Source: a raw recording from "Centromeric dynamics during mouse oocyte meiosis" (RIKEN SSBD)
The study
A collection of confocal time-lapses of mouse oocytes in meiosis, concerned with SUMO, the PIAS ligases, Sgo2, PP2A and centromeric cohesion.

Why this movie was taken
It is one of several recordings in which individual PIAS family members (PIAS1 to PIAS4) are tagged with mEGFP and followed; the file name marks it as a localisation recording. One oocyte expressing mEGFP-PIAS1 is shown; no other treatment is stated. Left panel: fluorescence, a maximum projection of 17 planes 1.5 µm apart, so depth is lost and signals at different heights can overlap. Green is mEGFP-PIAS1; magenta is not named for this set and is probably H2B-mCherry (chromosomes). Right panel: transmitted light, middle plane only. Scale 0.128 µm per pixel, field 33 µm. There are 217 frames about 3.01 min apart, from 0 to 650 min, but 118 are missing from this copy and are black. The stage at the first frame is not recorded. Jumps of the whole field are probably microscope re-centring. Images are smoothed, gamma 0.8, with one fixed contrast per channel, so a weak channel can show mostly background; bleaching is uncorrected.

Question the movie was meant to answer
Where is mEGFP-PIAS1 in the oocyte relative to the magenta signal, and does its distribution or intensity change over time? (Inferred from the record and file name.)

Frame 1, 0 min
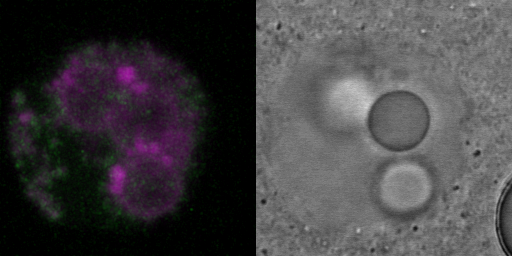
This is a fully grown mouse oocyte still in prophase I, with homologous chromosomes paired as bivalents inside a large intact nucleus, the germinal vesicle. Transmitted light shows its smooth nucleoplasm, roughly 25 µm across, set in granular cytoplasm. The three spheres inside are nucleolus-like bodies, one in focus and two at other heights.

The probable H2B-mCherry signal marks chromatin that partly wraps these bodies, with denser clumps at their surfaces that are probably pericentromeric heterochromatin; other chromatin lies along the nuclear margin.

In oocytes generally, high cAMP and low CDK1 activity hold this arrest. When CDK1 activates, the envelope breaks down, chromosomes condense and a spindle forms. At anaphase I, separase cuts cohesin along the arms, while Sgo2 with PP2A protects it at centromeres so that sister chromatids stay together. PIAS1 is a SUMO E3 ligase, helping attach SUMO to chromatin and other nuclear proteins; the recording asks where it sits as this system changes.

For now, mEGFP-PIAS1 is dim and grainy but clearly nuclear: it fills the germinal vesicle and is nearly absent from the cytoplasm. Within the nucleus it is about twice as strong over chromatin as in the chromatin-poor nucleoplasm, and strong over some peripheral chromatin. It hardly differs between thin chromatin and the densest clumps, so it is not concentrated at presumed pericentromeric heterochromatin. Because depth is projected, overlap alone cannot establish chromatin binding.

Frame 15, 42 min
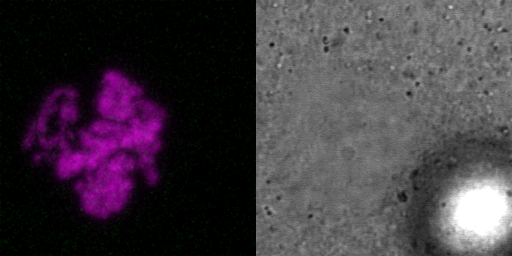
The oocyte has left prophase: its nuclear envelope has broken down and its chromosomes are condensing. The nuclear outline is still sharp at 24 min; by 30 min it is blurred and the nucleolus-like bodies are dissolving, and by 33 min little of either is left, so breakdown takes less than ten minutes. A granule-poor patch of former nucleoplasm remains, with one small, faint sphere, perhaps a nucleolar remnant. CDK1 activation probably drove this by phosphorylating lamins, pore proteins and nucleolar components.

The chromatin has drawn in from the nuclear margin into a mass about 18 µm across. Thick threads and loops, clearest in a group at one side, show chromosomes compacting but not yet resolved into separate bivalents. Condensin-driven compaction probably explains the brighter H2B signal.

mEGFP-PIAS1 leaves in two steps. As the envelope fails, the signal between chromosomes goes first, so that at 30 to 33 min PIAS1 still outlines the condensing chromatin, several times brighter than its surroundings. It then fades over the next nine minutes to a faint but detectable haze on the chromatin, while the cytoplasm becomes slightly brighter. This suggests that a soluble nuclear pool dilutes into the cytoplasm and a chromatin-associated pool is then released; degradation could contribute, but bleaching alone would not follow breakdown so closely.

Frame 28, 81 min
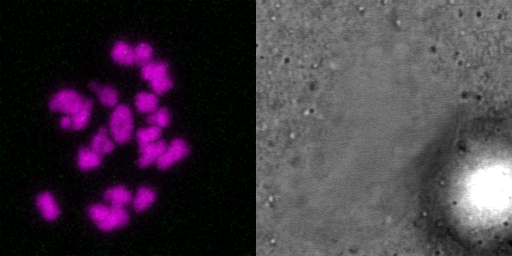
The oocyte has moved into early prometaphase I: its chromatin has resolved into compact bivalents, which have then begun to spread apart. By 69 min the threads have shortened into thick rods and rings with clear gaps, as expected if condensin compacts each pair and topoisomerase II removes entanglements while chiasmata hold the homologues together. The rings probably reflect arms bowed between links. Fewer than the expected 20 bivalents can be counted because some overlap in projection.

Spreading came mostly later. The group was about 20 µm long at 69 min and about 25 µm at 81 min, with one bivalent now well apart from the rest. In other mouse oocytes, chromosomes congress along the surface of a spherical spindle toward the rim of its future equator, forming a prometaphase belt (PMC12457643); an enlarging microtubule ball probably explains this spreading. The granule-poor zone remains around them, consistent with a forming spindle excluding organelles, and the nucleolar remnant is no longer visible in this plane.

mEGFP-PIAS1 has lost the faint chromatin haze of 42 min: by 66 min the chromosomes are barely brighter than their surroundings. A few faint specks over them are no stronger than noise, so no centromeric enrichment is detectable.

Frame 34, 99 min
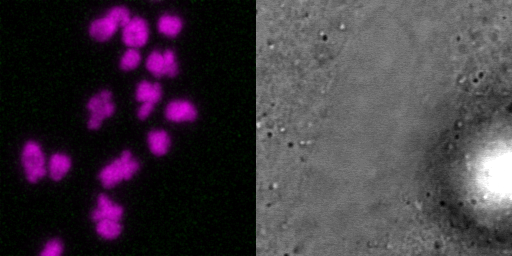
The bivalents are dispersing further in prometaphase I, mainly along one axis. The group was about 25 µm long at 81 min; it now spans at least 32 µm, with bivalents cut off at both ends of the field, while its width has grown only slightly, to about 22 µm. Clusters have opened into single or touching bivalents, several with lobed outlines, as expected for homologues still linked by chiasmata.

The granule-poor zone is elongated along the same axis. This suggests the microtubule array is enlarging, with kinesins and early attachments pushing chromosomes outward. With no spindle marker, the bivalents could be forming a belt seen from the side or lying along an elongating spindle. Either way, they have not congressed to a tight metaphase plate. Fewer are visible, probably because some lie outside the imaged volume, so none need have been lost.

mEGFP-PIAS1 remains near background, with no consistent enrichment on chromosomes or at presumed centromeres.

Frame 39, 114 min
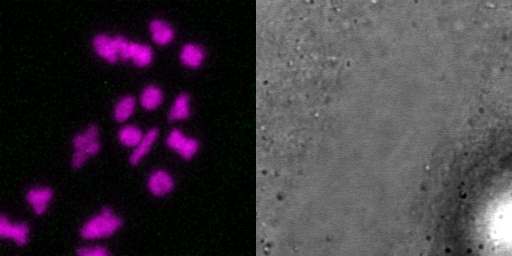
The bivalents are still dispersing in prometaphase I, now individually rather than as one group. Touching pairs come apart in steps: one overlapping pair is just distinguishable at 102 min and clearly separate by 108 min. A rod lying across a rounder bivalent is uncovered with little change in its length, about 5.5 µm, so it has moved or turned rather than been stretched. Spread also increases across the axis, from about 22 to at least 26 µm, with the outermost bivalent now cut off by the field.

Several bivalents change outline; one oval becomes two-lobed, as expected when linked homologues rotate or come under tension. In other mouse oocytes, unstable kinetochore attachments and arm-pushing kinesins cause such movements, and probably do here. The wider spread and absence of a plate suggest stable biorientation has not been reached, though projection hides movement in depth.

mEGFP-PIAS1 stays near background; isolated specks, including a couple over one dim bivalent, do not persist across frames.

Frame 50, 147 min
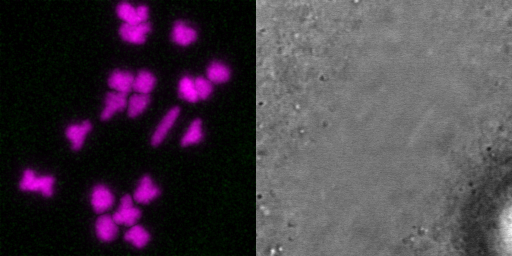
The bivalents keep rearranging in prometaphase I without congressing. About 19 can now be counted, close to the expected 20, within a scattered area about 32 by 27 µm. Bivalents coming back into view support the earlier reading that the missing ones were outside the field, not lost.

Movement is local and not all one way. The triangular and two-lobed bivalents beside the rod touch by 120 min, overlap by 132 min and reopen into separate shapes by 141 min. The dim bivalent instead approaches its central neighbours, from about 6 to 3 µm, joining a loose cluster of four. The rod keeps its length and orientation, while others remain lobed or pointed. Dynamic attachments and microtubule pushing on arms probably drive this shuffling, so the earlier dispersal seems to be giving way to reorganisation around the spindle. Stable biorientation is still not evident.

mEGFP-PIAS1 remains near background, with no persistent chromosomal or centromeric enrichment.

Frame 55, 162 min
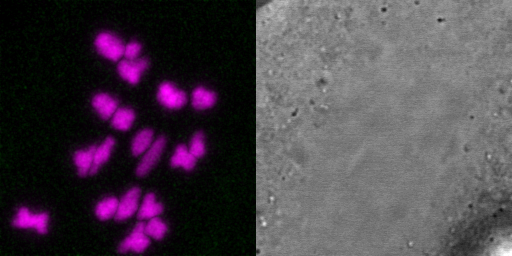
The bivalents continue to reorganise in prometaphase I, and several now share an orientation, perhaps as homologous kinetochores begin to engage opposite sides of the spindle. By 159 min the cluster of four has opened: its tapered member lies alongside the triangular bivalent, and by 162 min its oval member lies almost parallel to the rod. These bivalents and an oval in the lower group point roughly the same way. This could reflect tension along a common spindle axis, but without kinetochore or microtubule markers, parallel alignment alone does not show biorientation.

About 20 bodies can be separated at 159 min, matching the expected bivalent number; by 162 min two probably overlap. The group is slightly shorter, about 29 µm versus 32 µm, which fits dispersal having stopped, but there is no metaphase plate and one bivalent remains far from the others.

mEGFP-PIAS1 stays near background, without consistent chromosomal or centromeric enrichment.

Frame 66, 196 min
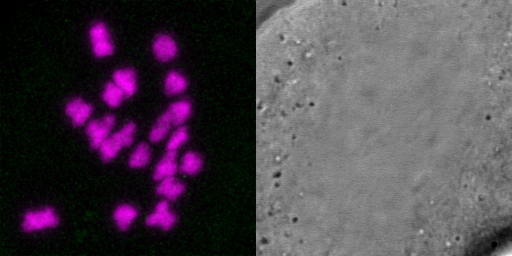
The bivalents are partly gathering in prometaphase I, probably a first attempt at congression. The lower group closes on the central bivalents mostly between 169 and 175 min: its oval member comes to about 3 µm from the left-hand pair, from nearly 7 µm at 162 min. One bivalent is left behind, and by 190 min a second sits beside it; by 196 min others lie nearer the first again, so the movement is uneven and partly reversible.

Several bivalents, including the rod, keep a similar slant throughout. By 196 min a loose row of central bivalents lies roughly across that slant, as expected if microtubules pull homologues toward opposite poles. This strengthens the earlier hint of a shared spindle axis, although projection and the lack of kinetochore markers leave it unproven. Bivalents beyond both sides of the row, and the two-lobed one still about 11 µm from its nearest neighbour, show that no metaphase plate has formed.

mEGFP-PIAS1 remains near background; a faint patch away from the chromosomes at 196 min is too weak to interpret.

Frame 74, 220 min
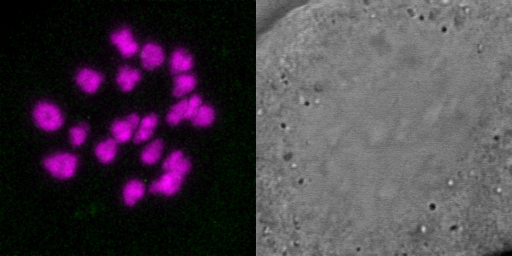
The oocyte is still in prometaphase I, but it has recovered its most distant bivalent. That two-lobed bivalent moves from about 11 to 5.5 µm from its nearest neighbour mostly between 199 and 205 min, roughly 1 µm per minute. Such directed movement suggests a kinetochore or chromosome arm captured by microtubules, though neighbours also shift. Its outline then becomes more compact, as rotation or lower tension could explain.

The whole group rounds up from about 27 by 23 µm to 23 by 23 µm, with about 20 bodies distinguishable at 199 min. The central bivalents keep their shared slant, but the neighbouring column splits into two clusters and upper bivalents spread around a chromosome-poor gap. This is probably reorganisation around the spindle; no metaphase plate has formed.

mEGFP-PIAS1 stays near background on the chromosomes. The faint cytoplasmic patch I called too weak to interpret persists throughout and follows the field's shifts, so it is probably a real structure. By 217 min a second faint spot lies across the group, about 26 µm from the first. Two signals on opposite sides could be PIAS1 near forming spindle poles, but unrelated PIAS1 accumulations or autofluorescence fit as well.

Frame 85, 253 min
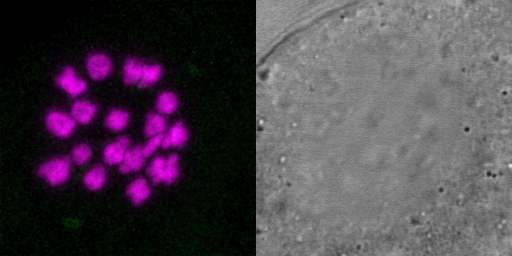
The oocyte is drawing its bivalents inward but has not aligned them, so it is still in prometaphase I. The group shrinks from about 23 to 20 µm across, mostly by 241 min and then slowly. The right-hand cluster opens, and part of it joins the central row by 235 min, making an oblique chain. A narrow bivalent in this chain is distinct by 253 min, perhaps stretched or simply seen edge-on. Microtubule capture and arm-pushing motors probably pull and push the set inward, but outer bivalents still surround a sparse area, with no metaphase plate.

mEGFP-PIAS1 remains near background on chromosomes. The cytoplasmic patch is now a clearer oval, about 2.5 µm long with a dim centre, and a second faint spot persists across the group, roughly 25 µm away. The line joining them roughly follows the central bivalents' slant, so they might be near spindle poles. Without a pole marker, unrelated PIAS1 bodies or autofluorescent vesicles remain possible.

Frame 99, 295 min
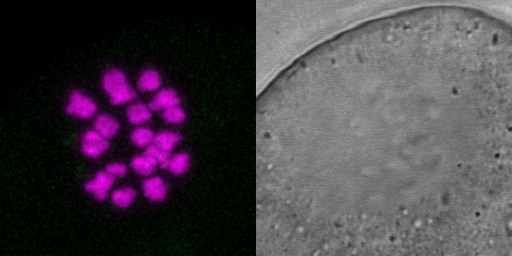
The oocyte is drawing its bivalents closer together in prometaphase I, with some starting to line up across a possible spindle axis. The group shrinks from about 20 by 20 to 16 by 18 µm, narrowing most after 274 min. The upper pair first overlaps, then separates by 274 min; one member enters the sparse centre, coming from about 7 to 3 µm from the nearest central bivalent by 289 min. A column forms there. One small, round bivalent becomes an oval lying across it, as rotation or opposing pulls on homologues could explain. Clusters still overlap and reopen, and outer bivalents prevent a true metaphase plate.

mEGFP-PIAS1 remains near background on chromosomes. Of the cytoplasmic signals, the one on the near side of the group stays clear to 295 min as a pair of spots, while the opposite one fades after 274 min and is only a faint candidate by 289 min. The two sides are then about 20 µm apart, joined by a line running across the column rather than along the former slant. If they mark pole regions, the spindle has probably turned and shortened; without a pole marker, unrelated vesicles or PIAS1 bodies remain possible.

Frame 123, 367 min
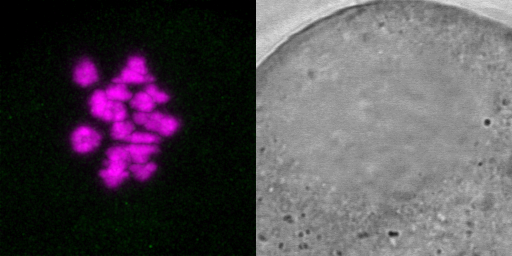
The oocyte is beginning to biorient its bivalents, with most forming a broad, imperfect plate in late prometaphase I. At 331 min they are still mostly compact and scattered over about 18 by 18 µm. By 355 min several are elongated and lie nearly parallel across a forming column, one of them a rod about 4.6 µm long and under 2 µm wide. The group then narrows, from about 17 to 14 µm by 367 min.

This shape is expected when microtubules pull homologous kinetochores toward opposite poles while chiasmata, held by arm cohesin, resist. The spindle axis therefore probably runs along the stretched bivalents, supporting the turned axis suggested at 295 min. The granule-poor zone, probably organelles excluded by the spindle, is elongated the same way, about 29 by 18 µm at 367 min. Two bivalents remain on one side, compact and rounded, one with a ring-like centre; they are probably unaligned and may lack opposing tension.

mEGFP-PIAS1 shows no enrichment on chromosomes. The cytoplasmic patch beyond the unaligned side persists from 322 to 355 min and is lost by 367 min, about when the plate tightens; this may be coincidence, and its identity is unknown.

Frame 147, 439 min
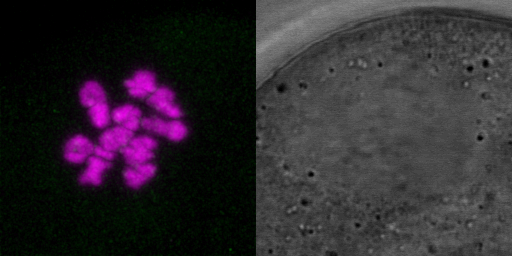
The oocyte loosens its broad plate into a more open, prometaphase-like arrangement, so the biorientation I described at 367 min was partial and unstable. At 403 min several bivalents still lie parallel across the column. By 415 min the lower part has opened, with a narrow bivalent beside the ring-like unaligned one; by 439 min another has separated from the centre to adjoin the upper outlier. The group widens from about 14 to 16 µm, while bivalents point in several directions.

Kinetochores probably detached and reoriented. In mouse oocytes, Aurora B/C stays near the attachment sites even on stretched bivalents, keeping attachments unstable (PMC7363986). A spindle strongly tilted toward the viewer is less likely, because the granule-poor zone keeps a similar length and direction, about 28 by 16 µm. No homologues have visibly separated to opposite poles, consistent with checkpoint inhibition of APC/C and intact arm cohesin.

mEGFP-PIAS1 begins to reappear on the bivalents. Weak foci outnumber those in the surrounding cytoplasm from about 409 min, and by 439 min many bivalents carry small spots, including a pair on the ring-like one seen at 415 and 439 min. H2B brightness changes little from 403 to 439 min and the spots do not follow it, so bleed-through is unlikely. This is still metaphase-I chromatin with homologues joined, so recruitment starts before they separate.

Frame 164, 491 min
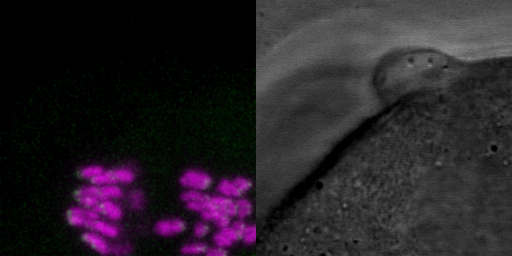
The oocyte has entered anaphase I: homologues have separated into two sets, centred about 14 µm apart at 491 min. Their rods lie parallel to the separation axis, as expected when microtubules pull centromeres poleward with arms trailing. APC/C has probably activated separase, cutting arm cohesin and releasing chiasmata; onset falls between 479 and 491 min. One chromosome lags on the inner side of one set, and dim bodies on the inner side of the other may be further laggards.

Just before this, the bivalents formed a loose rosette, and the ring-like outlier moved in to join it between 458 and 473 min, narrowing the group from about 17 to 15 µm. That late gathering may have helped satisfy the checkpoint. The homologues part along the direction the granule-poor zone already pointed, so the spindle was probably lying in the image plane.

mEGFP-PIAS1 foci strengthen steadily through this stretch. By 473 min nearly forty dot the still-joined bivalents, almost none lying elsewhere. After separation both sets carry them, shifted on average more than 1 µm poleward of the chromatin, many at the pole-facing ends of rods. Mouse chromosomes are telocentric (PMC8486315), so this suggests centromeric or kinetochore PIAS1, loaded before anaphase.

One set lies near the cortex. A surface protrusion elsewhere contains no visible chromatin, so it may be a bleb rather than the polar body.

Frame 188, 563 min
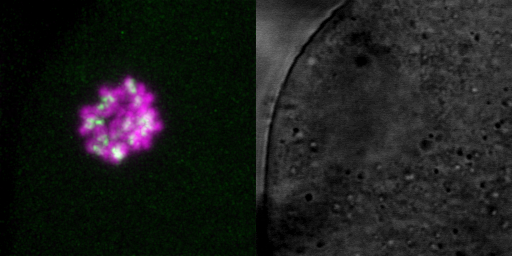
The oocyte has completed homologue separation and probably entered meiosis II. By 509 min one chromosome set lies alone in the field, a dense plate about 10 µm long by 527 min, as expected in telophase I. By 563 min it has opened into a rosette about 11 µm across, probably dyads around a meiosis II spindle seen end-on. It lies about 8 µm inside the smooth cell surface in a granule-poor zone, so this is probably the retained set. The other set and a polar body are not visible; completed cytokinesis cannot be confirmed.

mEGFP-PIAS1 becomes much stronger on these chromosomes: pale grains along the inward-facing edge and lower end at 527 min become bright, discrete foci by 563 min, several clustered on the inner parts of the rosette. The brightest foci roughly triple between 494 and 563 min while the surrounding cytoplasm rises by about half, so local binding increases faster than abundance. H2B was already bright at 527 min, so bleed-through is unlikely. This strengthens the centromeric or pericentromeric reading, although no centromere marker confirms it.

The rise continues a build-up that began on joined bivalents. In another oocyte of this set, foci grow just as clearly at the ends of metaphase I bivalents that have not separated, so meiotic exit is not needed for recruitment, though it might add to it.

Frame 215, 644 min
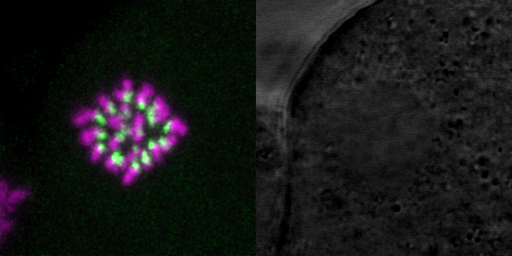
The oocyte has finished meiosis I by extruding a polar body and is organising its dyads in meiosis II. From 569 min, chromatin enters the field in a compartment beyond the oocyte surface, and by 602 min enough is visible to confirm the polar body I could not find at 563 min.

Inside, the dyads first spread into an open C-shaped group about 14 µm across, then close again by about 620 min into a rosette of similar size, with most rods radiating outward by 644 min. This fits late prometaphase or metaphase II seen nearly along the spindle axis, with microtubules gathering centromeres and pushing arms outward. A granule-poor zone surrounds the group, but without a spindle marker, full alignment is unproven.

mEGFP-PIAS1 brightens until about 602 min and then holds steady to 644 min, capping the inward-facing ends of most rods while arms stay largely unlabelled. In telocentric chromosomes, this strongly supports centromeric or pericentromeric binding, where PIAS1 could promote local SUMOylation. The visible polar-body chromatin shows no comparable foci, and is no brighter in this channel than its weak surroundings. Both anaphase sets carried PIAS1, so the polar-body set has probably lost it or failed to keep recruiting it, although it is only partly in the field.

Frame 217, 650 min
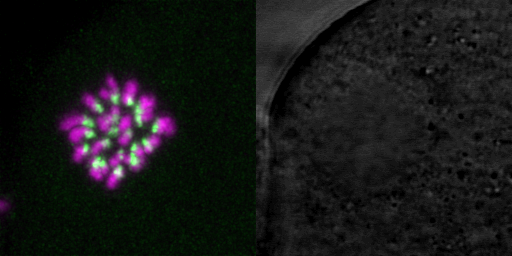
The oocyte holds its meiosis II arrangement: the dyads keep their neighbours in a rosette still about 15 µm across, and no sister chromatids separate to opposite poles. This fits late prometaphase or metaphase II, with centromeric cohesin still holding sisters together. In other mouse oocytes, Emi2 then keeps APC/C inactive until fertilisation, but six minutes cannot establish that arrest. Local adjustments continue, such as two neighbouring dyads at the lower right drawing their labelled ends together, probably through dynamic kinetochore attachments.

mEGFP-PIAS1 remains at the inward-facing ends with similar brightness, so its enrichment is stable over this interval. One outer dyad's cap resolves into two spots roughly 0.6 µm apart, perhaps sister centromeres, though this is near the resolution limit. Central dyads carry weaker signal, which could reflect their orientation or depth.

Overall, PIAS1 starts nuclear and chromatin-associated, leaves the chromosomes soon after nuclear envelope breakdown, and is undetectable on them for most of prometaphase I. It returns as foci on late meiosis I bivalents, before homologues separate, and strengthens through anaphase I into meiosis II. Whether it SUMOylates targets there is not shown.

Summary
A mouse oocyte carries paired homologues through meiosis I, separates them, and holds sister chromatids together for meiosis II. At 0 min this oocyte is in prophase I; its nuclear envelope breaks down between 24 and 33 min, probably through CDK1, and chromatin condenses. Bivalents resolve by about 66 min, disperse until about 114 min, then gather slowly, probably through microtubule capture and pushing on arms. A broad plate at 367 min loosens by 439 min, probably through unstable attachments; the granule-poor zone keeps its direction, so a strongly tilted spindle is less likely. An outlying bivalent rejoins by 473 min, and homologues separate between 479 and 491 min, as expected when separase cuts arm cohesin. Polar-body chromatin enters view from 569 min, and the retained dyads form a rosette that lasts to 650 min, with sisters not visibly separating.

mEGFP-PIAS1 is clearly nuclear at first and stronger over chromatin. It leaves the chromosomes within about half an hour of envelope breakdown and stays near background through most of prometaphase I. Foci return on bivalents from about 409 min, are numerous by 473 min, and become bright by 563 min. Diffuse cytoplasmic signal is also higher at 439 and 650 min than at 114 min.

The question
The movie answers this partly: clearly for timing and position, less so for identity and cause. At 0 min, mEGFP-PIAS1 is nuclear, stronger over chromatin than nucleoplasm, and not concentrated in the brightest chromatin. It still marks condensing chromatin at 33 min, is faint at 42 min and gone by 66 min. From then until about 400 min it shows no reliable chromosomal enrichment. Weak foci exceed background from 409 min and are clear by 439 min, while homologues are still joined; at 491 min both separating sets carry them, displaced poleward. At 602–650 min PIAS1 caps the inward ends of most dyads while arms stay largely unlabelled. In telocentric mouse chromosomes this strongly suggests centromeric or pericentromeric PIAS1, but no centromere or kinetochore marker confirms it. Rising expression may contribute, and weak earlier binding could lie below detection.

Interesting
1. Centromeric PIAS1 loading begins in late meiosis I, not after anaphase. Here foci precede homologue separation by about an hour, and in a second oocyte of the set (L7) they grow at the pole-facing ends of bivalents that never separate during the recording. In a third (L13) they become clear only around anaphase. I am confident of the change but not of its trigger: elapsed time, rising expression and cell-cycle stage all change together. Measure the focus-to-cytoplasm ratio at matched expression, or stain endogenous PIAS1 with CREST and Sgo2 in early and late metaphase I and in metaphase II; a SUMO-ligase mutant would test function.

2. Polar-body chromatin shows no comparable foci from 575 to 644 min, although both anaphase sets carried them. It may lose PIAS1 because it lacks a recruiting factor or sufficient PIAS1. Confidence is moderate, since it is only partly in the field. In L13, the set lying in what is probably the polar body also loses its foci. Image whole oocytes, including the polar body, in three dimensions.

3. Persistent cytoplasmic patches lie beside the bivalents, on one side from 196 to 355 min and on both sides from about 217 to 289 min. Their joining line turns as the bivalents reorient. They could be PIAS1 near spindle-pole material, or autofluorescent vesicles. Their persistence is fairly secure, their identity is not. Image tubulin and pericentrin alongside PIAS1, with uninjected oocytes as an autofluorescence control.

